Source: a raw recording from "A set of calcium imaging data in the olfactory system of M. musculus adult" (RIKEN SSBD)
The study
Two-photon GCaMP imaging in living adult mice of sensory neuron cell bodies, their axon terminals in glomeruli, and mitral/tufted cells. The collection compares activity during nasal airflow (natural breathing, artificial sniffing or continuous flow) and during odors at several dilutions.

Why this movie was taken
It is one odor trial of many, in a tracheotomized mouse, with GCaMP3 in mitral/tufted cells (dendrites in glomeruli, inferred). Octylamine 1:100 (inferred from a file label) is given for 12 s; onset near 55 s is inferred, not recorded. Artificial sniffing, one cycle per 0.6 s, is also inferred; there is no breathing trace. Both panels show the same 378 x 24 µm strip. Top: fluorescence, fixed contrast, lightly smoothed. Bottom: dF/F against the 48-53 s mean, blurred by 4 µm: black no change, red +30%, yellow +80%, white +150% or more, blue -25%, cyan -50%. Each of 286 frames averages 3 scans, 0.098 s apart, covering 48.0-75.8 s of an 81 s recording. No motion or bleaching correction; detector offset not subtracted. No structures are labelled.

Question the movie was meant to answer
Does mitral/tufted calcium signal change around the odor exposure, and if so where, when and in what temporal pattern?

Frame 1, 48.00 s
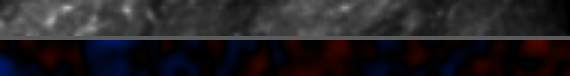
Mitral and tufted cells are the output neurons of the olfactory bulb. Each typically sends one apical dendrite into a single glomerulus, where its tuft receives glutamate from the axons of sensory neurons sharing one odorant receptor. Local interneurons inhibit both the sensory terminals and the tufts, so an odor can excite some glomerular outputs and suppress others. Calcium enters the tufts through voltage-gated channels and NMDA receptors during depolarization and spiking, and GCaMP3 reports that entry with a lag of tenths of a second. Because the tracheotomy uncouples breathing from nasal airflow, artificial sniffs can set when odor, and the mechanical push of air that some sensory neurons also sense, reaches the nose. The trial asks how octylamine, an amine, alters this output.

About 7 s before the inferred odor onset, the tufts appear to be at baseline. Resting GCaMP3 marks textured patches of neuropil with a few brighter spots, probably dendrites or small somata, separated by darker bands that may be glomerular borders or vessels. The dF/F shows only weak, scattered rises and dips that follow no such patch, fitting noise or small spontaneous fluctuations; one frame cannot reveal sniff-locked activity.

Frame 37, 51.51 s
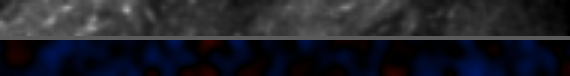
Mitral and tufted cells have no odor response yet, but tufts in two regions already follow a weak rhythm at the inferred sniff rate. GCaMP3 in the broad central patch rises and falls by about 4% either side of its mean every 0.6 s, and the dimmer neuropil beyond the dark band beats almost in step, by about 3%. The bright-spot patch, the neuropil next to it and the dark band show little of it.

Because tracheotomy separates breathing from nasal flow, these beats probably report artificial sniffs. In other work, rhythmic air movement drives sensory neurons without odor, partly through mechanosensation (PMC7378796), and some superficial tufted cells respond to clean-air inhalations (PMC6597857). Traces of odor in the airstream could do the same. Brain movement is less likely: the tissue shows no matching sideways shift, and the patch with the most texture hardly beats, although small focus shifts are harder to exclude.

The bright-spot patch instead wanders slowly, from about 5% below its mean near 50 s to 4% above near 51 s, within baseline flicker.

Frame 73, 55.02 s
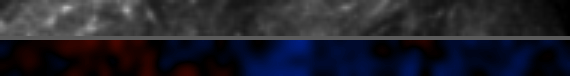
Mitral and tufted cells still show no odor response at the inferred onset; tufts in the central patch and beyond the dark band go on following the 0.6 s rhythm. Beats in the central patch grow slightly, peaking 7-12% above its mean at 52.9, 53.6, 54.1 and 54.6 s. The dip of about 8% at 55.0 s is an ordinary trough of this rhythm, so it is not odor-evoked inhibition. The region beyond the dark band rises and falls at the same moments, as expected if one sniff drives both.

The bright-spot patch shows two small swells, to about 6% near 54.0 s and 9% near 54.7 s, and is back near 2% by 55.0 s. The later ones fall close to beats of the central patch, so they may be weak shared airflow drive, but they remain close to baseline flicker.

That neighbouring regions differ in how strongly they follow the rhythm suggests that their sensory axons, or the tufts they drive, differ in sensitivity to airflow. Without a breathing trace the link to sniffs stays an inference, though the period matches.

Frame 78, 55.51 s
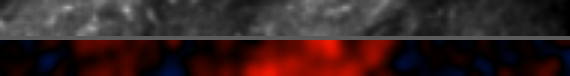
Tufts in the broad central patch have abruptly taken up calcium, the first change here clearly larger than the baseline rhythm. The patch stays slightly below its mean through 55.41 s, with the beat due near 55.3 s almost absent; then within one frame GCaMP3 rises to about 17% above baseline on average, locally more, across about 90 µm. Its texture brightens in place while the dark band and the dimmer neuropil beyond it stay at baseline, so brain movement is an unlikely cause.

This is probably the first odor-laden sniff, about 0.5 s after the inferred onset: receptor axons release glutamate and many tufts depolarize together. The rise starts close to the trough where the next beat of the earlier rhythm was due to begin, as expected if odor is carried in by a sniff. In other bulb recordings, external tufted cells and electrical coupling synchronize sister tufts, which could explain the near-simultaneous rise. The patch is uneven and may hold more than one glomerulus.

The bright-spot patch stays within baseline flicker, at about 3%. One frame cannot exclude a spontaneous burst; persistence or repetition with sniffs would support odor drive.

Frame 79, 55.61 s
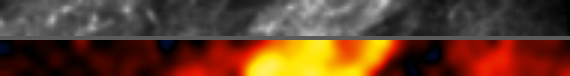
Tufts in the central patch are still taking up calcium steeply: GCaMP3 climbs from about 17% to about 70% above baseline on average in one 0.1 s step, and to about 80% in its core. Such a rapid second step suggests depolarization and spiking continued as sensory axons released more glutamate, although GCaMP3's own lag stretches the rise. A weaker zone near 55-60% within the patch fits two glomeruli or unevenly driven tufts.

Both neighbours of the central patch now join. The dimmer neuropil beyond the dark band reaches about 20-25% from near baseline, and the neuropil between the central and bright-spot patches reaches about 15%, while the dark band stays near 3%. These are probably separate, more weakly driven glomeruli. Their receptors may be less sensitive to octylamine and so recruited later, but small responses starting at the same time could also have been hidden by noise at 55.51 s.

The bright-spot patch is unchanged, at about 4%, and so has not responded yet. The selectivity across regions argues against whole-field movement, but a single rise cannot rule out airflow or a spontaneous burst.

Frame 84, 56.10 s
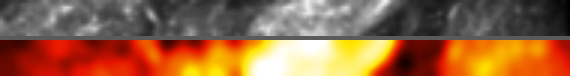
Tuft calcium in the central patch peaks and ebbs with the first odor-laden sniff, while the bright-spot patch responds late. Central GCaMP3 peaks at 55.80 s, near 140% above baseline on average and past the 150% display limit in almost half the patch, then falls to about 120% by 56.10 s. The neuropil beyond the dark band peaks near 70% at 55.90 s and falls to 58%; the neuropil between the two patches peaks near 57% and eases. The low dark band argues against scattered light explaining these neighbours. The ebb begins within about 0.1-0.2 s, so one sniff's excitation is brief and GCaMP3 follows its fall partway.

The bright-spot patch is still near 6% at 55.80 s, then climbs to about 25% by 56.10 s, roughly 0.5 s behind the central patch. It climbs while the others ebb, so a fresh sniff is not the cause; weak, long-latency drive or release from inhibition fits better. A thin bright process along its edge rises much earlier, to about 36% by 55.80 s, with the neighbours, so it probably belongs to a differently driven cell.

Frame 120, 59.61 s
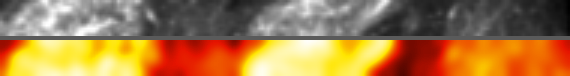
Tufts now follow a strong rhythm at the inferred sniff rate while their mean calcium levels diverge. From 56.4 s GCaMP3 beats every 0.6 s in the central patch and in the neuropil on either side of it. The second central beat is the largest, near 160% above baseline, as if successive sniffs sum; later peaks shrink to about 135% and troughs deepen from 120-125% to about 95%. The neuropil beyond the dark band swings between about 50% and 80%, with a steady mean. Each sniff thus brings a burst of drive, and calcium falls partway before the next.

The bright-spot patch is recruited gradually, from about 25% to 100% above baseline, across about 90 µm, as expected for one glomerulus. It climbs in steps, rising during each beat and stalling between, so drive accumulates from sniff to sniff. Glutamate input to other glomeruli can facilitate over inhalations (PMC8059884), through growing odor concentration or entrained external tufted cells.

The neuropil between the patches loses strength, from about 60% to 35-40%, possibly by adaptation or growing inhibition. These opposite trends argue against scattered light or a shared focus shift.

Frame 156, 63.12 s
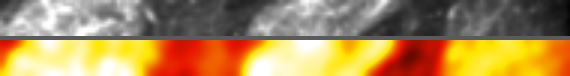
About 8 s after the inferred onset, tufts are settling into region-specific calcium levels on which each sniff adds a beat. In the central patch, peaks slip from about 130% to a steady 120% above baseline while troughs deepen to about 80%; the beats are not weakening, but the level between them sinks.

The bright-spot patch climbs until about 61 s and peaks near 125% at 62 s, with local spots higher, then just begins to ease. Small beats emerge on its plateau, a swing of about 10%, so tufts there now rise and fall with single sniffs too. Depolarization probably balances calcium removal, with adaptation and inhibition limiting further growth.

The neuropil beyond the dark band does the opposite of the central patch: its mean climbs from about 60% to 75%, its troughs rise and its swing stays near 30%, so a sustained component grows beneath unchanged beats. Growing odor or waning inhibition could explain this. In other glomeruli, repeated inhalations can raise the tonic part of the glutamate signal (PMC8059884).

The neuropil between the two strong patches stays near 33%, which fits persistent adaptation or lateral inhibition.

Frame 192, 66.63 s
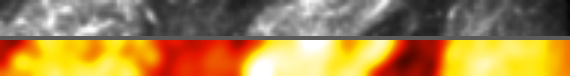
Tufts in the bright-spot patch are losing sustained calcium while odor is probably still present, since a 12 s exposure from 55 s would end near 67 s. GCaMP3 there falls gradually, its beat peaks sinking from about 120% to 80% above baseline. Yet its sniff beats grow, from a swing of about 10% to 13-18%, and peak roughly 0.1 s after those of the central patch. So the glomerulus does not simply fall silent: the build-up between sniffs fades while each sniff still drives a burst. Some spots dim more than others, so tufts weaken unequally.

The central patch swings between about 75% and 115%, with almost unchanged beats. The neuropil beyond the dark band keeps rising, with peaks from about 90% to 100% and troughs from about 60% to 75%. A general fall in odor, bleaching or a shared focus shift therefore fits poorly. Local causes are more likely: adaptation of this glomerulus's receptor neurons, presynaptic inhibition or transmitter depletion at their terminals, or growing inhibition of the tufts.

The neuropil between the strong patches beats weakly around 30%, without recovery.

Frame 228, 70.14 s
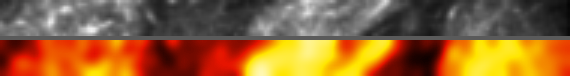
Tufts lose their sniff beats region by region, as expected if octylamine ended near 67 s, while most keep raised calcium about 3 s later. The last full beat peaks at 67.2-67.3 s. The bright-spot patch then falls from about 78% to 50% above baseline by 67.7 s and nearly levels off, with its next beats almost gone, so fresh odor drive was probably lost within one sniff. The neuropil beyond the dark band loses its beats over about three sniffs but stays at 75-80%. The central patch keeps beating, more weakly: peaks fade from about 115% to 80% and troughs to 60%. The neuropil between the strong patches sinks to about 20%.

GCaMP3 is fast enough to fall by 40% of baseline within 0.3 s during a central beat, so indicator decay cannot hold these levels up. The central beats suggest that sniffs still carry lingering odor to sensitive receptors. The steady signal beyond the dark band suggests sustained firing no longer paced by sniffs, or slow calcium removal. Prolonged glutamate signals after odor offset are known in other glomeruli (PMC8059884).

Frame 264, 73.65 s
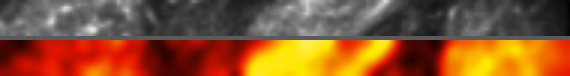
Tufts in the central patch still rise and fall with the inferred sniffs, while the other regions hold raised calcium almost without a beat, and none has clearly returned to baseline about 6.5 s after the inferred odor offset. Central beats shrink from a swing of about 20% to 10% above and below a level that slips from about 75% to 65%. The neuropil beyond the dark band stays flat near 80% until about 72.5 s, then fades to about 65%. The bright-spot patch holds near 45-55% until about 72 s, then slips to 30-35%, with a few spots lasting longer. The neuropil between the strong patches stays at about 15-20%.

A pause followed by a fall does not fit simple indicator decay, which strengthens the case for continuing excitation. Shrinking central beats are what a slowly clearing odor would give if this glomerulus has the most sensitive receptors, in keeping with its being recruited first. The unpaced signal beyond the dark band fits less well, and may reflect prolonged receptor-neuron firing, lasting tuft depolarization or slow calcium removal. The stable texture argues against a large focus shift.

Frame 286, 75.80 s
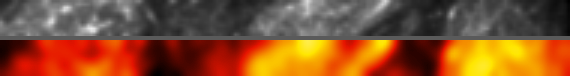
Nearly 9 s after the inferred odor offset, tuft calcium has stopped falling steadily, and no responding glomerular region recovers fully before the movie ends. GCaMP3 holds near 33% above baseline in the bright-spot patch and near 65-70% beyond the dark band, where small ups and downs of a few percent are no larger than noise. The neuropil between the strong patches averages about 17%, and its part nearest the bright-spot patch has come down to about 10%.

The central patch stays near 67% and still fluctuates at about the 0.6 s period, now by only about 4% either side of its level. That is the size of its beat before odor, so the odor-driven part of the rhythm has largely faded and ordinary airflow drive could account for what is left. Its raised level must then come from something not paced by sniffs, such as lasting receptor-neuron firing, prolonged tuft depolarization or slow calcium removal. Lingering odor remains possible but should have kept the beats large.

Overall, octylamine probably drove excitation that differed between regions in onset, growth, sniff following and persistence; no region showed sustained suppression below baseline.

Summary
Receptor axons drive mitral/tufted dendrites in glomeruli, local interneurons limit that drive, and GCaMP3 reports the calcium entry with a lag. Before odor, tufts in the central patch and beyond the dark band beat weakly, by 3-5%, every 0.6 s, the inferred sniff period. At 55.51 s the central patch rose about 17%, reaching about 140% at 55.80 s. Both its neighbours joined by 55.61 s, and the bright-spot patch by 56.0-56.1 s. Strong 0.6 s beats then ran through the odor on levels that diverged. The bright-spot patch climbed stepwise to about 125% near 62 s, then lost its sustained level while its beats grew. The central patch kept its beats as its level sank, the neuropil beyond the dark band gained a sustained component, and the neuropil between the patches weakened early. Growing odor, facilitation, adaptation and inhibition, weighted differently per glomerulus, probably explain this. After 67.3 s the bright-spot patch stepped down and beats vanished there and beyond the dark band; central beats shrank to their pre-odor size. At 75.8 s the main patches stayed raised and part of the neuropil between them was within about 10% of baseline.

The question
The movie answers it well. Mitral/tufted calcium changes clearly: local onset at 55.51 s, broad recruitment by 59.61 s, diverging levels by 66.63 s, incomplete recovery at 75.80 s. The pattern is a staggered rise, then sustained excitation carrying a beat at the inferred sniff rate, then a slow decline in which beats fade before the level does; the dark band stays low and no region is persistently suppressed. Three other trials of this field show the same rhythm, with the central patch first or tied for first and the bright-spot patch last, so this is not a spontaneous burst. Odor identity and timing remain inferred, no odor-free trial was compared, and no breathing trace proves that the beats are sniffs. The uncorrected detector offset makes amplitudes hard to compare between regions.

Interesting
First, tufts beat at the sniff period even before odor, most strongly in regions that later responded fast. In other work airflow alone drives sensory neurons, partly by mechanosensation (PMC7378796). In all four trials the odor rise began near the same phase of this rhythm, just before a trough. I am confident of the rhythm, moderately of its airflow origin. Changing or stopping the sniffs, with a calcium-insensitive fluorophore, would test it.

Second, sustained and beating signals separate. The bright-spot patch lost its level while its beats grew; the neuropil beyond the dark band gained level under constant beats, and after offset kept the level without beats. Glutamate input alone can facilitate, adapt or become tonic in different glomeruli (PMC8059884), so lateral inhibition is not required. I am confident of the pattern, not its cause. Imaging glutamate and receptor terminals in these glomeruli would help.

Third, the bright-spot response peaks near 125% in this trial but about 95%, 50% and 30% in trials 2, 4 and 5, while the neuropil beyond the dark band reaches the same peak each time. That suggests glomerulus-specific habituation, which after prolonged odor was traced to receptor neurons (PMC4585128), but the field shifted by several micrometres and resting brightness changed. Longer gaps between trials and a fixed focus would test it.

